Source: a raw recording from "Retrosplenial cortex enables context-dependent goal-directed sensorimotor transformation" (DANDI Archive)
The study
Thirsty head-fixed mice learn to lick for water within 1 s of a 3 ms deflection of one whisker, but only during one of two background noises, which alternate every 20 trials; licking after a 10 ms tone is always rewarded. The authors ask how context changes the flow of cortical activity from sensation to movement.

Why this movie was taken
It is one of many widefield recordings made during the task, not chosen for its content. Awake female mouse PB185, left dorsal cortex through the cleared skull; jRGECO1a (line inferred), brighter means more neuronal population calcium. No laser silencing is listed. One dF/F panel, -1.9% (black) to +8.0% (white), relative to each pixel's 25th percentile in the clip. Anterior right, lateral up, midline along the bottom; top right corner is outside the brain and can flicker. Approximate positions (x, y %): whisker S1 (36,42), whisker S2 (34,26), auditory (26,18), tongue/jaw S1 (61,41), tongue/jaw M1 (74,52), anterolateral motor (80,66), whisker M1/M2 (70,81), retrosplenial (43,90). 200 frames, 0.15 s each (15 raw frames averaged), 0-29.85 s; 27.8 µm pixels before 2x enlargement. Brown noise, whisker rewarded: 2.9 s whisker, no lick; 13.1 s whisker, lick ~13.5 s, water; 23.0 s tone, lick ~23.5 s, water. Other movements unlisted. No haemodynamic, motion or bleaching correction was applied for this clip; single cells are not resolved.

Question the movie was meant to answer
Where and when does cortical signal change around whisker and tone stimuli, with or without licking, and between trials?

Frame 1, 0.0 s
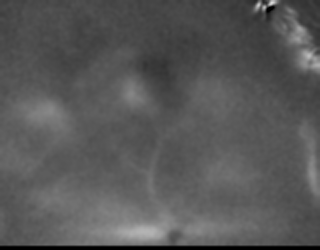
The left dorsal cortex of an awake mouse is in a waiting state before any stimulus, with low, patchy ongoing activity. jRGECO1a reports calcium entering neurons as they fire, so each pixel pools many cell bodies and much neuropil. Its signal outlasts firing: single cells in Thy1-jRGECO1a mice have a half-decay of about 0.11-0.18 s [PMC6181368], so events blur over a few tenths of a second.

In the mouse, a whisker deflection reaches whisker S1 through brainstem and thalamus, and S1 then excites S2 and whisker motor cortex. Licking engages tongue and jaw sensory and motor areas and anterolateral motor cortex. The task asks how a brief whisker input, rewarded in this brown-noise context, becomes a lick or fails to; the tone offers a second route to the same movement.

Now the strongest signal lies over retrosplenial cortex along the midline, with weaker patches in posterolateral cortex, probably visual areas, and in or near whisker S1. Part of the midline signal is a sharp band joined to a bright, branching line, probably a blood vessel, so blood or tissue shift may add to retrosplenial firing there. Whisker motor cortex is only faintly raised, and tongue/jaw and anterolateral motor areas show no distinct focus. This pattern fits spontaneous activity in quiet waiting, though small whisker or body movements could contribute.

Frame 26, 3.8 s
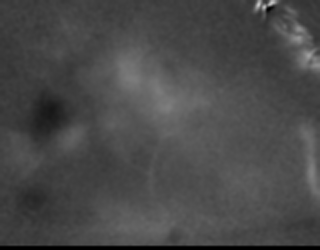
The mouse's waiting cortex is cycling between active and quiet states, and the unlicked whisker deflection at 2.9 s lands on that shifting background. Before the stimulus, neurons in posterior, probably visual, cortex became active together, joined by retrosplenial cortex and small somatosensory patches near 1.2 s. By 1.8 s most areas had fallen quiet, especially around whisker S1 and S2, before activity partly recovered. Such rapid regional swings suggest synchronized changes in neuronal firing, as known from quiet wakefulness, although unseen movements and blood signals could contribute.

The clearest change at the deflection is in medial somatosensory cortex, probably limb areas, where jRGECO1a climbs from about 0 to 2.7% by 3.0 s and halves by 3.2 s. Whisker S1 rises more modestly, by about 2% between 2.9 and 3.2 s, with small foci near S1 and S2 and a separate patch near tongue/jaw S1, while posterior and retrosplenial signals drop. The timing fits whisker input joined by a small body movement or startle, but similar patches appeared before it, so this trial alone cannot isolate an evoked response. By 3.8 s the somatosensory activity is diffuse, with no strong focus in tongue/jaw M1 or anterolateral motor cortex. In other mice, spread from whisker to frontal cortex is also weaker when they fail to lick [PMC8285666].

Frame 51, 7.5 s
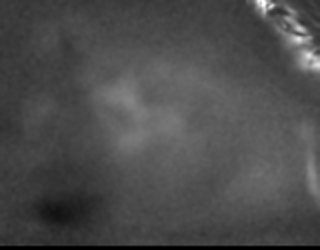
Without any new stimulus, the waiting cortex keeps cycling between regional activity and quiet, so its ongoing dynamics alone can produce patches in whisker S1. A patch anterolateral to whisker S1 is active at 4.2 s and contracts to a small spot by 4.3 s. By 5.0 s jRGECO1a is raised in probable visual cortex, retrosplenial cortex and an area near tongue/jaw S1. Probable visual cortex then falls to baseline within about 0.3 s, by 5.4 s, and becomes active again around 6.5 s, so it runs through two separate bouts. By 6.9 s nearly the whole hemisphere is quiet.

Somatosensory cortex recovers in steps: medial, probably limb, areas flash briefly at about 7.1 s and are quiet again at 7.2 s, while posteromedial cortex drops, and patches in and around whisker S1 follow at 7.4-7.5 s with a weaker rise near whisker motor cortex. These areas are reciprocally connected in mice, so this could reflect spontaneous firing or small limb and whisker movements; the brain edge changes too by 7.5 s, so movement is possible. The speed favours neuronal activity over slower blood changes. These unprompted patches strengthen the earlier caution about the response at 2.9 s.

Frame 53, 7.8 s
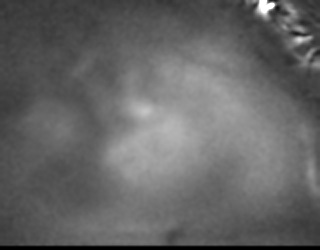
The spontaneous somatosensory rise is now becoming a broad sensorimotor event, recruiting tissue well beyond whisker S1. Within 0.15 s, jRGECO1a climbs across anterior and medial somatosensory cortex, probably including limb areas, and along an arc through tongue/jaw S1 and M1 toward anterolateral motor cortex. A lateral patch anterior to whisker S2 then blends into this arc, while a compact focus strengthens near whisker S1, so the active populations change even as the overall signal rises. The posteromedial low has already largely lifted, and probable visual cortex is modestly raised.

No task stimulus explains this. In other mouse recordings, whisking, limb or face movements drive similarly broad activity through motor commands, sensory feedback and arousal, so an unlisted movement is a likely guess; a spontaneous wave is the alternative. Tissue shift could add to the signal. Areas linked to licking can thus become active without a cue, so their activation alone is not evidence of a lick.

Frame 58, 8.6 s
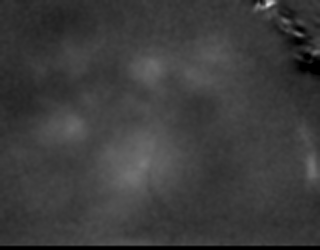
The broad sensorimotor event crests near 8.0 s and then collapses across most of the hemisphere within about 0.6 s, which suggests that neurons in many areas stop firing at nearly the same time. The crest spans medial somatosensory cortex and the arc from lateral cortex through tongue/jaw areas toward anterolateral motor cortex, while probable visual cortex joins slightly later, around 8.0-8.1 s.

The shutdown is uneven. The compact focus near whisker S1 and the frontal part of the arc have largely faded by 8.4 s, but medial somatosensory cortex, probably limb or trunk areas, keeps a shrinking patch. By 8.6 s only weak islands remain there, in probable visual cortex and anterior to whisker S2. jRGECO1a's slow decay may mean that firing ended before the signal did, but the different rates point to some continued local activity.

A brief limb or body movement would fit this pattern, as would a spontaneous wave ending in a quiet phase. The brain edge also changes, so tissue shift may contribute; blood alone is usually slower.

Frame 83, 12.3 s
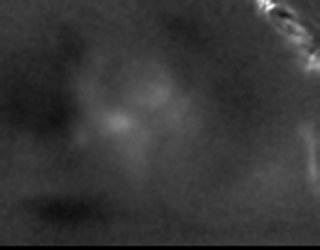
Waiting cortex goes through a deep local silence and then returns to somatosensory activity, all without a task stimulus. Medial somatosensory cortex falls quiet by about 8.9 s with most of the hemisphere, then becomes active again around 9.2-9.8 s, so this is a fresh rise and not a lasting remnant of the earlier event. From about 9.5 s, jRGECO1a around tongue/jaw S1 and neighbouring lateral somatosensory cortex drops, briefly recovers at 9.8 s, and falls below the display floor by 10.5 s, while probable visual cortex is raised. Neurons there have probably stopped firing together, as in a local down state, through lost excitatory drive or increased inhibition. Blood volume rising after the 8.0 s event could deepen the drop, but its near-complete recovery by 11.1 s is fast for blood alone.

Retrosplenial cortex then becomes active around 11.0 s, and most areas quieten by 11.7 s. From 12.0 s the pattern reverses: a compact focus in or near whisker S1 is strongest at about 12.2 s and persists at 12.3 s with a patch anterolateral to it, while posterior and retrosplenial cortex fall low. The brain edge changes at 12.0 s, so a small movement is possible. Whisker S1 is thus already active 0.8 s before the next deflection, possibly from whisking or spontaneous firing, so any response must be judged against this shifting baseline.

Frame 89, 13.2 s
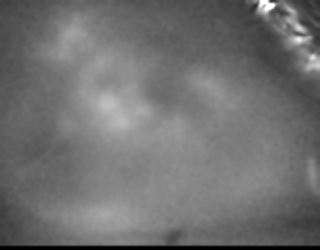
The cortex moves from shifting spontaneous activity into a hemisphere-wide response just after the 13.1 s whisker deflection and before the recorded lick at about 13.5 s. Before the stimulus, jRGECO1a activity shifts anterolaterally from the whisker S1 focus, then appears near tongue/jaw S1 and in posterolateral cortex in or near auditory cortex, with no tone; probable visual and retrosplenial cortex also recover from their lows by about 13.0 s.

At 13.2 s, a compact focus in or near whisker S1 jumps from about 2% to 5% in 0.15 s, and whisker S2 rises by about 2%. This is a much larger step than in the unlicked trial, so its size, timing and place support sensory drive through thalamus. Within the same 0.15 s, signal rises across whisker motor, retrosplenial and medial somatosensory cortex; the medial rise also followed the 2.9 s deflection, but the motor and retrosplenial rise did not. Probable visual cortex does not yet change. This breadth suggests rapid spread, probably joined by movement preparation, whisking or arousal, though the sampling is too coarse to order the areas. The brain edge and a midline spot also change, so tissue motion may contribute; one trial cannot show that this activity causes the lick.

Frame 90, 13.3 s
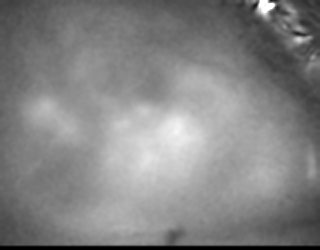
The response moves from whisker cortex into a broad sensorimotor state just before, or at the edge of, the recorded lick near 13.5 s. Within 0.15 s, the compact focus in or near whisker S1 loses its contrast, chiefly because its surroundings rise; its own signal falls only from about 5.4 to 4.5%, and the posterolateral patch near auditory cortex falls by about a quarter. Meanwhile, jRGECO1a climbs steeply in medial somatosensory cortex, probably limb and trunk areas, with its strongest focus posteromedial to tongue/jaw S1. It also rises across tongue/jaw areas, near anterolateral motor cortex and in probable visual cortex, where it doubles, so distant populations are recruited almost together.

The strongest site is not the main licking area, so whole-body movement, with limb feedback and arousal, probably adds to any lick preparation. The uncued 8.0 s event recruited similar tissue, which favours a shared movement or state component over a purely whisker-specific one. The modest fall of the whisker focus fits a brief evoked burst ending, blurred by the indicator's own decay, so no active inhibition need be assumed.

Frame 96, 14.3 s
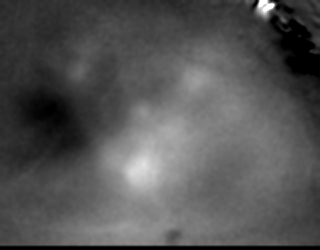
Around the recorded lick at about 13.5 s and the water that followed, the mouse's cortex carries the broad response into licking-related areas, then shuts down unevenly. From 13.5 to 13.7 s, jRGECO1a strengthens through tongue/jaw S1 and stays high along the arc to anterolateral motor cortex. This fits motor drive for licking joined by touch and jaw feedback, though the sampling cannot separate them.

At 13.8 s, the strongest activity shifts to posteromedial somatosensory cortex, probably hindlimb or trunk, and a compact focus outlasts the fading arc to 14.3 s. The 8.0 s event also left a medial remnant, so posture or limb movement remains a likely contributor. A small spot near auditory cortex and whisker S2 appears at 14.0 s, perhaps driven by licking or reward sounds.

Probable visual cortex stays active until 14.0 s, then falls to the display floor by 14.3 s. That speed suggests synchronized loss of firing, as in the earlier local silence, perhaps deepened by blood-volume change.

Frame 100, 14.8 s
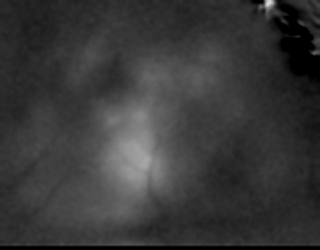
After the reward, activity in medial somatosensory cortex flares once more before the cortex quietens. By 14.4 s, the compact focus in probable hindlimb or trunk cortex has widened into a strong patch, and it then shrinks and weakens to 14.8 s. A new limb or posture movement would fit, with sensory feedback reactivating these neurons. The patch near auditory cortex and S2 also rises briefly at 14.4 s, perhaps from licking sounds. Frontal and retrosplenial signals mostly decline, while a lateral patch extends toward S2 until 14.7 s and then fades. Probable visual cortex recovers from its low within about 0.3 s, again faster than blood alone would usually allow.

Thin dark branches sharpen across the active medial patch from 14.4 s, and others appear posteriorly. They are probably surface vessels. Dilation about 1 s after the broad activation would fit neurovascular coupling known in mice, and extra absorption could hasten the apparent calcium decline; tissue shift is the alternative.

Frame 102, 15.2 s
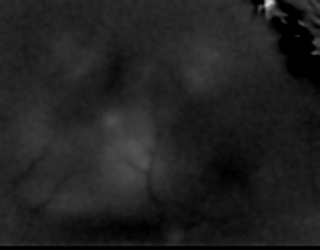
The mouse's cortex is now leaving the post-reward active state, as neurons across most of the hemisphere reduce their firing together. Within 0.3 s, jRGECO1a in the probable hindlimb or trunk patch falls from about 4% to a faint remnant, so the movement or feedback that reactivated it at 14.4 s has at least paused. A small spot in or near whisker S1 and a weak patch lateral to tongue/jaw S1 outlast it, perhaps from residual whisking or licking. A patch near auditory cortex and S2 is clearest at 15.0 s, then fades.

Retrosplenial cortex and frontal cortex near whisker motor areas sink toward the display floor. Lost excitation or stronger inhibition could silence these neurons, but this low comes about 1.5 s after the broad activation, when rising blood volume would also absorb light. Posterior vessels sharpen even without strong signal around them, which supports dilation, though tissue shift remains possible; the darkest areas may therefore overstate the silence.

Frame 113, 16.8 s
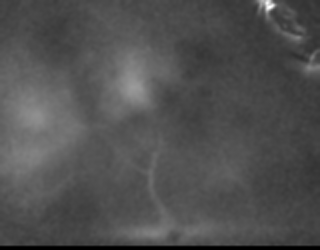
The mouse's cortex briefly reactivates after the reward, then shifts from medial somatosensory activity to a lateral and posterior pattern with no new stimulus. At 15.3-15.5 s, neurons in probable hindlimb or trunk cortex rise again to a few per cent, far below the earlier flare, perhaps as posture settles. By 15.8 s jRGECO1a there has dropped, while a focus appears in probable visual cortex. Activity anterolateral to whisker S1, toward S2, follows at 15.9 s, beside a transient low near tongue/jaw S1. Both active regions weaken around 16.2-16.4 s, then strengthen together by 16.8 s, with the posterior one broadening. This resembles the waiting state's regional cycling, though whisking could contribute.

The medial vessel passes gradually from dark to bright between about 15.0 and 16.5 s. That smooth course fits dilated vessels narrowing again as blood volume falls, although the brain edge also changes between 15.5 and 15.8 s and tissue settling may add a small step. A midline band brightens with the vessel, so it is not clear retrosplenial firing.

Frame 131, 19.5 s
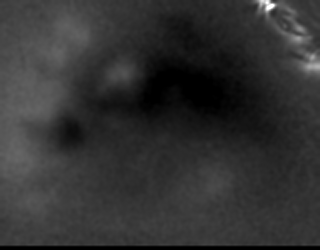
The mouse's cortex is alternating between local activity and deep local silence with no task stimulus, so neighbouring regions are out of step. The active patch between whisker S1 and S2 gives way to a low from 17.2 s. This low is deep at 17.4 s, eases, and deepens again at 18.1 s, while probable visual cortex first stays active, then fades. By 18.5 s, within 0.3 s, the silenced site has flipped to activity, which keeps growing to 18.8 s. At 19.1 s it has two separate foci, while probable visual cortex falls below the display floor and posteromedial cortex also dips. By 19.5 s the posterior silence has shrunk to a small remnant, and a new one spans tongue/jaw S1 and neighbouring anterior somatosensory cortex, sparing a spot near whisker S2.

These sharp, rapidly reversing lows fit local down states, in which neurons stop firing together before rebounding; a drop in arousal after the reward is a guess. Blood changes alone would usually be slower. The medial vessel fades out by about 17.6 s and the midline band by about 18.1 s, at a pace that fits a vascular origin for both.

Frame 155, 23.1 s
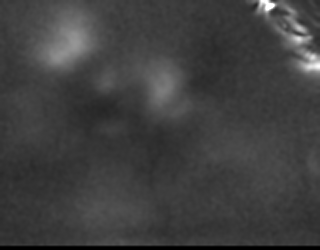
The tone at 23.0 s reaches a cortex that has recovered from deep local silence, and it probably drives auditory cortex before the lick at about 23.5 s. By 23.1 s jRGECO1a is strong, about 3.6%, in and just posterior to auditory cortex, up from about 1.5% just before. This fits sound input relayed through thalamus. Yet the same tissue had risen to about 3% at 19.8 and 22.1 s and to 2.7% at 22.8 s without a tone, so the tone response stands only modestly above spontaneous auditory bouts. A second focus between whisker S1 and tongue/jaw S1 was already faintly present at 22.5 s, so it may be ongoing activity rather than lick preparation. Anterolateral motor cortex shows no distinct focus yet.

Beforehand, the silence grew across tongue/jaw and frontal cortex by 20.1 s and largely lifted by about 20.9 s. Activity then rose around whisker S1, S2 and tongue/jaw S1 while probable visual cortex fell silent from about 20.9 to 21.5 s, joined by posteromedial and retrosplenial cortex, and recovered by 21.8 s. This reversal supports local down states, and by 22.5 s most areas were calmer.

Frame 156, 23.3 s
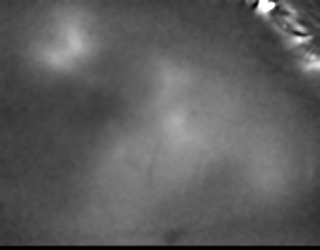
The tone-driven auditory activity is now joined by a broad sensorimotor state, just before the recorded lick at about 23.5 s. Auditory cortex itself climbs further, to about 4.8%, above any of its untriggered bouts, which strengthens the case for a sound response. Within the same 0.15 s, jRGECO1a climbs across medial somatosensory cortex, probably limb and trunk areas, and along an arc through tongue/jaw S1 and M1 into frontal cortex. The tissue between, in whisker S1 and S2, stays much lower, so this is separate recruitment and not a front spreading outward from auditory cortex. A new small focus appears posteromedial to tongue/jaw S1, near the site that led at 13.3 s, so the tone and whisker routes appear to converge on similar tissue. This fits lick preparation joined by body movement and arousal; the uncued 8.0 s event shows the pattern is not specific to licking.

The auditory patch has two lobes after a 10 ms tone, through continued firing or indicator decay. Probable visual cortex stays comparatively low, unlike at 13.3 s. The earlier focus between whisker and tongue/jaw S1 weakens, supporting ongoing activity rather than lick preparation. A vessel and a midline spot darken, so tissue shift may contribute.

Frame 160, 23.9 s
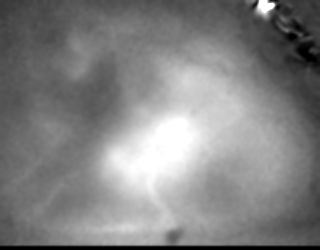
The mouse's tone response passes from auditory cortex into a licking-related state, then into a much stronger activation of body somatosensory cortex. The auditory patch declines from about 4.8% to 3.5% by 23.4 s and 2.3% by 23.7 s, so its tone-evoked firing is waning but outlasts the 10 ms tone. Meanwhile jRGECO1a builds along the arc through tongue/jaw S1 and M1 toward anterolateral motor cortex, as expected for lick commands joined by touch and jaw feedback around the lick at about 23.5 s. Whisker motor cortex stays comparatively low until 23.7 s, and a small focus in probable visual cortex appears at 23.6-23.7 s, then blurs.

After this near-plateau, medial somatosensory cortex, probably limb and trunk areas, surges within 0.15 s to the display ceiling at 23.9 s. A similar shift followed the 13.5 s lick, so a postural or limb movement during drinking is a likely cause. In the same step, retrosplenial signal doubles from about 2.7 to 5.8%, the medial vessel turns bright and a midline band appears. Such a step across the whole medial cortex is what tissue shift would give, so it probably inflates part of this jump.

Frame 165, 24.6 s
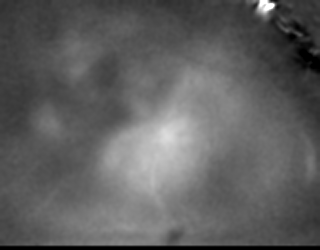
The body-related activation after the tone reward peaks and then runs down, as expected if a limb or postural movement during drinking is ending. At 24.0 s activity in medial somatosensory cortex, posteromedial to tongue/jaw S1, widens so that about twice as much tissue sits at the display ceiling, and the posterior lobe is still near that ceiling. The posterior lobe leaves it first, by 24.3 s, while the anterior focus stays there until 24.4 s, so sensory feedback may differ between body parts. The focus shrinks steadily to 24.4 s and drops sharply by 24.6 s, leaving a broad, moderate patch. jRGECO1a's decay probably stretches this decline, so firing may have peaked and fallen earlier.

The licking-related arc through tongue/jaw areas fades more gradually, which fits continued but weakening licking. Whisker S1 stays much lower, so the activation remains regionally selective. A small spot in probable visual cortex becomes distinct by 24.6 s as its surroundings dim, possibly a return of local ongoing activity.

The medial vessel and midline band are brightest at 24.0 s and begin to fade at 24.6 s, so tissue shift or blood probably exaggerates both the peak and the final drop.

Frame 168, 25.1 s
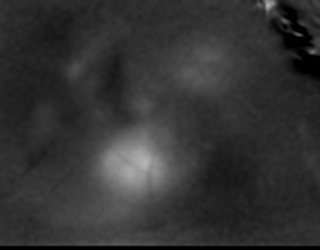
The mouse's cortex is leaving the tone-reward state, and activity contracts onto one body region while motor and frontal areas quieten. At 24.6 s the strongest site is still the focus posteromedial to tongue/jaw S1. By 24.8 s that focus has dimmed and the peak lies in the posterior lobe, probably hindlimb or trunk cortex, which stays compact and weakens only slowly to 25.1 s. Sustained sensory feedback from a settling posture could keep these neurons firing. A similar remnant outlasted the arc at 14.3 s, so this ending may be common to both rewarded licks.

The licking-related arc breaks up, leaving a weak patch lateral to tongue/jaw S1, perhaps from residual mouth feedback. Signal near whisker motor cortex and the spot in probable visual cortex also fade.

The medial vessel loses its bright contrast between 24.6 and 24.8 s as the brain edge changes, and looks faintly dark by 25.1 s. The first step is too abrupt for dilation alone, so tissue shift probably exaggerates the first part of the decline; the later darkening could be dilation after the strong activation.

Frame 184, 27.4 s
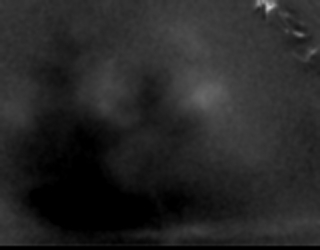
The mouse's cortex ends its reward-related state and returns to spontaneous cycling, which ends in a deep posterior silence. The last focus in probable hindlimb or trunk cortex fades within about 0.4 s, before the brain edge changes, so tissue shift alone does not explain the loss.

From 25.8 s, neurons near whisker S1 and in probable visual cortex become active separately. By 26.7 s the somatosensory activity has extended anteriorly; by 27.0 s it has split, with a new patch near tongue/jaw S1 that persists at 27.4 s. This suggests a travelling wave or successive recruitment of neighbouring areas; whisking or mouth movement is possible. A similar lateral and posterior pattern followed the earlier reward. Auditory cortex meanwhile goes silent on its own, falling to the display floor at 27.2-27.3 s beside still-active visual tissue.

Probable visual cortex stays active until 27.3 s and then falls by more than 3% within 0.15 s, together with posteromedial and retrosplenial cortex, which drop below the display floor by 27.4 s. Two silences at different sites and times favour local down states after active phases, through lost excitation or inhibition; interneuron firing can end such active phases in awake mice [PMC5444901]. The still-bright midline band probably reflects blood or tissue shift.

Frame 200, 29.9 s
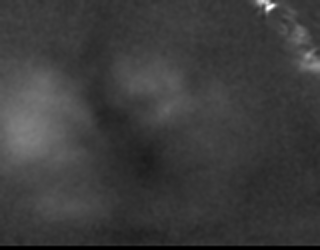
The waiting cortex recovers from its deep posterior silence and resumes rapid regional cycling without a listed stimulus. By 27.9 s, retrosplenial and posteromedial cortex have recovered, leaving a smaller low in probable visual cortex and a new one just anterior to whisker S1. Within about 0.3 s, both lows lift and a strong focus appears in or near whisker S1, consistent with neurons rebounding together from a local down state. By 28.7 s that focus has gone and posterior activity has extended medially. At about 29.0 s probable visual cortex dips sharply while medial somatosensory cortex, probably limb areas, brightens; a spot near whisker S1 and S2 follows at 29.1 s as tongue/jaw cortex goes low. By 29.9 s posterior cortex and a two-lobed somatosensory patch are active, separated by a low.

Auditory cortex also lights up at 27.9 s without a tone, probably rebounding from its own silence at 27.2 s. It reaches only about half the 23.3 s peak, but it adds to the untriggered auditory bouts that make the tone response less certain from one trial. The clip ends as it began, with spontaneous activity able to mimic a sensory focus; whisking remains possible. Tissue shift near 29.0 s, when the brain edge changes, may exaggerate that reversal.

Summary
Mouse sensory cortex receives whisker or sound input through thalamus and engages frontal and tongue/jaw areas for licking. jRGECO1a shows this as pooled calcium. Between stimuli, cortex cycled between patches of activity and silence, including lows near tongue/jaw S1 (10.5, 20.1 s), in posterior cortex (12.3, 21.0, 27.4 s) and in auditory cortex (27.2 s). An uncued sensorimotor event crested near 8.0 s, probably with movement.

After the unlicked 2.9 s deflection, medial somatosensory cortex rose briefly (3.0 s) and whisker S1 rose modestly, without a lasting motor response. After the 13.1 s deflection, a focus near whisker S1 (13.2 s) was overtaken within 0.15 s by broad activity that reached tongue/jaw and frontal areas around the lick. After the 23.0 s tone, auditory cortex rose (23.1-23.3 s) and a similar sensorimotor arc joined it by 23.3 s. Both rewarded licks were followed by strong activity in probable limb and trunk cortex (13.8-14.4, 23.9-24.0 s), which outlasted the arc. Spontaneous cycling then resumed.

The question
The movie answers this partly. It shows clearly that signal changes between trials as well as around stimuli (7.8-8.0, 12.3, 18.6, 27.4 and 29.9 s). The jump near whisker S1 at 13.2 s is the best-supported sensory event: it is the largest 0.15 s rise there in the clip, even after subtracting the hemisphere-wide rise. The response near 3.0 s is ambiguous. Auditory cortex reached its highest signal after the tone (23.3 s), but it also became active without one (12.9, 19.8, 22.1, 22.8 and 27.9 s). Broad sensorimotor activity accompanied both licked trials (13.3-13.7, 23.3-23.9 s) and did not develop after the unlicked deflection. It is not specific to licking: it also appeared uncued at 8.0 s, and in another recording of this mouse an arc through tongue/jaw and frontal cortex followed an unlicked deflection. With one trial of each type, 0.15 s sampling, unlisted movements and no blood or motion correction, order and cause remain open. Context cannot be tested, because only brown noise was present.

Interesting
1. Probable limb and trunk cortex outlasted the licking arc after both rewards and left a brief remnant after the 8.0 s event. This could be feedback from posture or limb movement. I am moderately sure of the pattern but not its cause. In a calcium-insensitive recording from another mouse, medial cortex brightened by over 4% within 0.15 s around licks, so tissue shift or blood could inflate it, though that change was broad and had no compact focus. Body video, limb mapping and motion correction would test it.

2. Local silences moved and reversed within about 0.3-0.6 s while neighbouring areas stayed active (18.1-19.5, 27.2-28.2 s). They could be local down states in a drowsy or quiet mouse. I am moderately sure: blood alone is usually slower, and quiet periods of the calcium-insensitive recording, though from another mouse, showed no such patches and local steps two to three times smaller. Simultaneous electrode recordings, pupil tracking and haemodynamic correction would test it.

3. Probable visual cortex rose with the whisker trial (13.3 s) but stayed comparatively low after the tone (23.3 s). Auditory input can suppress visual cortex in the dark [PMC6544434], but sound-evoked visual activity can also follow small body movements [PMC9905016], so a different movement or prior state could explain it. I have low confidence. Many tone and whisker trials, matched for baseline and movement, would separate these.

